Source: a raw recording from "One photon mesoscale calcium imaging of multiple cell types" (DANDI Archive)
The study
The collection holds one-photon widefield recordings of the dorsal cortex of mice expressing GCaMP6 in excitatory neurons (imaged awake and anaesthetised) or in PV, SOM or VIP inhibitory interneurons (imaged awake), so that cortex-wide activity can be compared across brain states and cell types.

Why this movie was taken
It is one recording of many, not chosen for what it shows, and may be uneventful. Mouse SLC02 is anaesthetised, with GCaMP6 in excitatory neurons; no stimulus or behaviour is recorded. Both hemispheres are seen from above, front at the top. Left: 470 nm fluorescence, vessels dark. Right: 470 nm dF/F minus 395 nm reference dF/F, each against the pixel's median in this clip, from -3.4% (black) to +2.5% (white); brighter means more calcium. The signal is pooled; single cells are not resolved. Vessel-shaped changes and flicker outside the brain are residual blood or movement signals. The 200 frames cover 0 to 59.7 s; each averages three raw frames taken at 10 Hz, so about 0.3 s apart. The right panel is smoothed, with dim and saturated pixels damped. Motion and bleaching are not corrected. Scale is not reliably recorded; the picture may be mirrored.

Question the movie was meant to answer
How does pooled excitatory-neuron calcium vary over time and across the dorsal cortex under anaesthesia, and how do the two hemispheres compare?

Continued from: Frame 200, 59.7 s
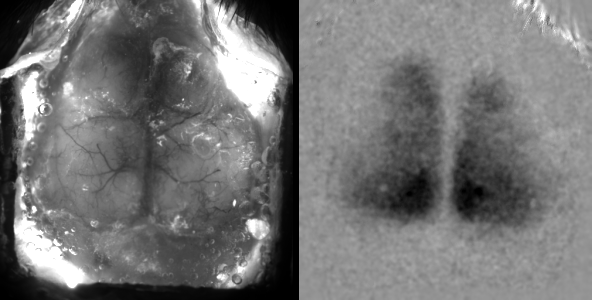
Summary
Excitatory networks in this anaesthetised cortex alternate between up states, when recurrent, callosal and thalamic input probably make many neurons fire together, and quieter down states. GCaMP6 reports their pooled calcium. Until about 10 s, activity is mostly regional and paired, jumping between somatosensory, retrosplenial and frontal cortex within 0.3 to 1 s. Broad up states follow at 10.8, 13.5, 15.6, 17.1, 21.9 and 24.0 s, the fifth emerging from a retrosplenial-centred low within 0.3 s. Lateral vessels darken from about 24.3 s and again from 39.6 s, consistent with delayed vascular responses. From 31 s, fast alternation rides on a slow, mainly frontal and somatosensory decline that becomes near-global at 41.7 to 45.3 s. The 395 nm reference falls as well, frontally by about 2%, so blood probably deepens this slow part; it cannot explain sub-second swings. From 47.7 s, short up states repeatedly start in lateral, probably somatosensory, cortex, and widespread lows end them. The clip ends in a shared low, deepest posteromedially. Lows show calcium below the clip median, not proven silence.

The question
The movie answers partly. Calcium varies within fractions of a second to tens of seconds, and across regions: lows are strongest frontally at 44.7 s but posteromedially at 59.7 s. Retrosplenial cortex sometimes joins the rest (32.4 s) and sometimes opposes it (34.5 s). The hemispheres' mean signals are almost identical in time (correlation 0.99), with no resolvable lead at 0.3 s. Departures are local: one-sided foci at 38.4 s, at 40.2 s in the opposite hemisphere, and at 53.1 s, and a lopsided low at 57.0 s. The constant front-back offset matches a tilt of about 4 degrees of the midline, so it is mostly head orientation. Two other anaesthetised mice show similar fast, paired alternation but no such deep trough. This mouse awake also has matched hemispheres (0.94) but smaller swings, so symmetry alone does not mark anaesthesia. Blood, movement and bleaching affect amplitudes.

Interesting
Up states from 47.7 s often begin laterally and then peak nearer the midline on both sides (47.7 to 48.0, 51.6 to 51.9 and 54.3 to 54.6 s). In one hemisphere the medial peak returns to the same small site and sometimes flickers there alone (53.1 s), so a relay between fixed sites is as likely as a continuous wave. In anaesthetised rats, bursts start at shifting foci, mirror across hemispheres and depend on thalamus (PMC7835516). I am fairly sure of the shift, less of the mechanism. Faster imaging with thalamic recording, and silencing lateral cortex, would test this.

Retrosplenial cortex often departs from somatosensory and frontal cortex, deepening while lateral cortex peaks at 54.3 s. It may have separate drive; another widefield study found retrosplenial components most prominent in deep anaesthesia (PMC11116703). Electrode recordings and haemodynamic controls would test it.

Fur movement accompanies 18 of the 19 largest cortex-wide rises but only 2 of the 18 largest falls. Breathing or brief arousal could trigger recoveries, cortical reactivation could cause twitches, or movement could inflate the signal. It is not required: alternation continues while the fur is still (33.6 to 39.9 and 55.5 to 58.2 s). Respiration and muscle recording, with motion correction and a calcium-insensitive fluorophore, would separate these.

